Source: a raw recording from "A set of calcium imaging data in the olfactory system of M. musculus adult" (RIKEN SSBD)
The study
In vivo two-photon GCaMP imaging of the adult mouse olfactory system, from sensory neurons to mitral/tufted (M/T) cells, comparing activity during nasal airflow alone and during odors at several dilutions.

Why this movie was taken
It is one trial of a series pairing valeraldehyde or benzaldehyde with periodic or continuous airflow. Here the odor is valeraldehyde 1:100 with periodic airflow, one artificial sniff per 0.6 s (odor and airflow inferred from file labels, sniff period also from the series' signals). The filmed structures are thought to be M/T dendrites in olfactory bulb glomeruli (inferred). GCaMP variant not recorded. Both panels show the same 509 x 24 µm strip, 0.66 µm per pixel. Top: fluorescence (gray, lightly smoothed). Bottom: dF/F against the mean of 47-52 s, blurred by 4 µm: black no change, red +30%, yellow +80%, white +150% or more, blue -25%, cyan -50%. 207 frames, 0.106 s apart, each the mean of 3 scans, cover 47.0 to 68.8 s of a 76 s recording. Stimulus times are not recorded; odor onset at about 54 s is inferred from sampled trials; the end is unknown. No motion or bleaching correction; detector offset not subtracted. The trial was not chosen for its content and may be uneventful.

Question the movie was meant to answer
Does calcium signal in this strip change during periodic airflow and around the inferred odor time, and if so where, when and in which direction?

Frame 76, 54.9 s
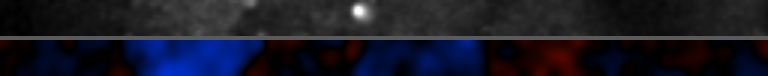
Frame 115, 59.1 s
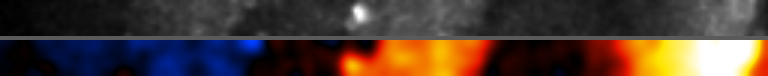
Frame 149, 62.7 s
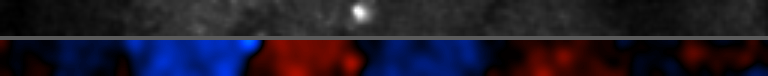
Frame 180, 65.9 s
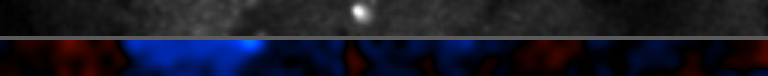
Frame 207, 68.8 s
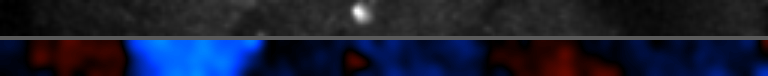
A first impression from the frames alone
Airflow-driven glomerulus is boosted on the first odor sniff, then loses its bursts for seconds after its odor-driven neighbors fall silent. Seen: the dendrites swing about -28% to +26% before odor and reach nearly +40% on the first odor sniff. Their peaks then sink to about -8% by 60.1 s, rebound briefly to about +8% at 61.4 s, fall to about -5% near 62.5 s, and recover to only about +10% by 68 s. Troughs deepen only modestly. Known: sensory neurons can respond to both airflow and odor, and they adapt; glomerular interneurons can suppress dendrites. Inference: odor may occupy or desensitize the transduction pathway that airflow also uses in this glomerulus's own sensory neurons (cross-adaptation). Alternatively, inhibition outlasts the active neighbors, with a brief release at odor offset. Bleaching cannot explain the recovery.

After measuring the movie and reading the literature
Odor blunts one glomerulus's airflow bursts for seconds
In two of two trials with the same odor, a spot in the mouse smell center that pulses with each puff of air pulsed harder on the first puff carrying odor, then about 40% more weakly for seconds after the odor ended, while two other air-modulated stretches beside it did not weaken.

What is untested comes first. No blank trial, sensory-axon recording, airflow trace or inhibition block exists, so the cause below is inference, from one field.

One glomerulus (G1) follows plain airflow. Its peaks before odor are +24.6±1.9%. The first sniff of valeraldehyde lifts them to +37%; within about four sniffs they fall near zero, rebound once to +6% at offset, stay near -3% for three seconds and reach only +7% by 66-69 s. The swing drops to 0.56 of its pre-odor size after odor and 0.76 at the end. The replicate gives 0.58 and 0.75, so 2 of 2 trials agree, while pre-odor windows vary by about 3%. The swing shrinks rather than vanishes, so 'loses its bursts' overstates it.

Weaker air pulses are unlikely: in both trials two other airflow-modulated stretches keep their swing (0.99-1.07) and one increases. Sniff rate is constant. Drift and saturation are negligible. Averaging and blur act alike before and after, and the excerpt simply ends before full recovery.

G1 is also an odor responder. Under continuous airflow, valeraldehyde excites it at +73%, adapting to +11% (one trial). After valeraldehyde, the three clearly driven glomeruli lose airflow swing and the three weakly driven regions do not. That pattern fits cross-adaptation: airflow and odor are thought to share receptors (cited), and lasting loss of odor responses has been placed in the sensory neurons, though the bulb contributes too.

Several results go against it. Benzaldehyde excites all six regions, yet airflow swing afterwards falls in three and rises in three, G3 about fivefold; drive does not predict loss. G1's loss after benzaldehyde is deeper (0.25-0.30) but recovers fully by 66-69 s, sooner than after valeraldehyde. G3 and G5 are driven harder than G1 without losing more. The offset rebound and the drop of G1 to -29% after benzaldehyde under continuous flow suit inhibition. Lingering benzaldehyde could explain G3's gain.

I therefore hold cross-adaptation of G1's own input at about 45%, outlasting inhibition at 33% and lingering odor at 15%. Against simple neighbor inhibition, region 255-335 is weakened only while odor is on. Nearest opened paper is Ogg 2015 (PMC4585128), on odor responses after odor; what remains new is the weakened response to plain airflow. The probable source, Iwata 2017, could not be read and may plot this trial.

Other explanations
1. Inhibition that outlasts the odor, from G1's own interneurons or from neighbors (about 33%).
For: offset rebound in 2 of 2 valeraldehyde trials. Benzaldehyde under continuous flow leaves G1 at -29% and then -27% of its steady level (1 trial). 255-335, beside the active glomeruli, is weakened during valeraldehyde.
Against: 255-335 recovers as soon as the odor ends (15.6, 11.3, 15.5), unlike G1. Valeraldehyde under continuous flow leaves G1 near baseline (+0.9%), though there is little drive there to suppress.

2. Lingering odor in nose or tubing that keeps G1 adapted or acts as an inhibitory ligand (about 15%).
For: after benzaldehyde, G3 gains a large sniff-locked signal (19 to 94, then 55) that wanes over seconds, as washout would. 500-580 gains too and keeps growing, which washout alone explains less easily.
Against, for valeraldehyde: G5, the strongest responder, is back within 5% of baseline by about 62 s while G1 stays low; adaptation of G5 could hide a residue.

3. Weaker airflow at or after odor (about 4%). Against: 2 regions unchanged and 1 increased in 2 of 2 trials. A local change of flow over part of the epithelium is not excluded; no airflow trace exists.

4. Bleaching, drift, averaging or excerpting (about 2%). Against: stable pre-odor windows, partial recovery, replication, glomerulus-shaped change.

5. Spontaneous fading (about 1%). Against: stable before odor and time-locked to onset in 4 of 4 periodic trials. No blank trial.

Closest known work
Nearest opened: PMC4585128 (Ogg 2015; passages). After 30 s of odor, glomerular responses to the same and similar odors fall while responses to olfactory nerve stimulation do not, so the site is judged peripheral. Left as new here: the weakened response is to plain airflow, sniff by sniff, after about 6 s of odor, in one glomerulus.

- PMC8474650 (Storace and Cohen 2021; opened, passages): bulb output adapts more than input for odors 6 s apart. Same: mitral/tufted loss lasting seconds. Differs: odor-on-odor, and it favors a bulbar site.
- PMC8691435 (honey bee, 2021; opened, passages): air and odor responses superpose; it cites Grosmaitre 2007 and Connelly 2015 for shared odor and mechanical transduction. Differs: no post-odor loss of air response in the passages read.
- PMC2227320 (Grosmaitre 2007), PMC4299258 (Connelly 2015): attempted, not open.
- PMC6597857 (artificial inhalation; opened, passages): clean-air responses in 9.5% of superficial tufted cells; small transients after odor attributed to incomplete clearance, which supports the lingering-odor rival.
- PMC3610170 (opened, passages): sniff-locked signals in clean air; no post-odor loss in the passages read.
- PMC3027679 (rat nasal flow; opened, passages): flow entrains mitral/tufted cells; no post-odor loss in the passages read.
- PMC11908152 (opened, passages): suppression of mitral/tufted glomeruli by intra- and interglomerular inhibition; supports rival 1.
- PMC7335155 (opened, passages): odor antagonism in sensory neurons; not airflow.

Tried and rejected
- Weakened airflow: not supported, local flow change not excluded.
- Sniff rate change: rejected.
- Sampling beat making false peaks: rejected by harmonic fits. Narrower bursts hidden by averaging: rejected by folding.
- Saturation, repeated frames, drift: rejected.
- My earlier claims that loss is 'graded' by odor drive and that airflow responses elsewhere are normal: withdrawn as general rules. They hold only in part for valeraldehyde and fail for benzaldehyde.
- Phase change of about 100 degrees after benzaldehyde in G1 and G3: seen, not interpreted.
- First fit script failed on syntax, rerun.
- The literature searches used gave no direct report.

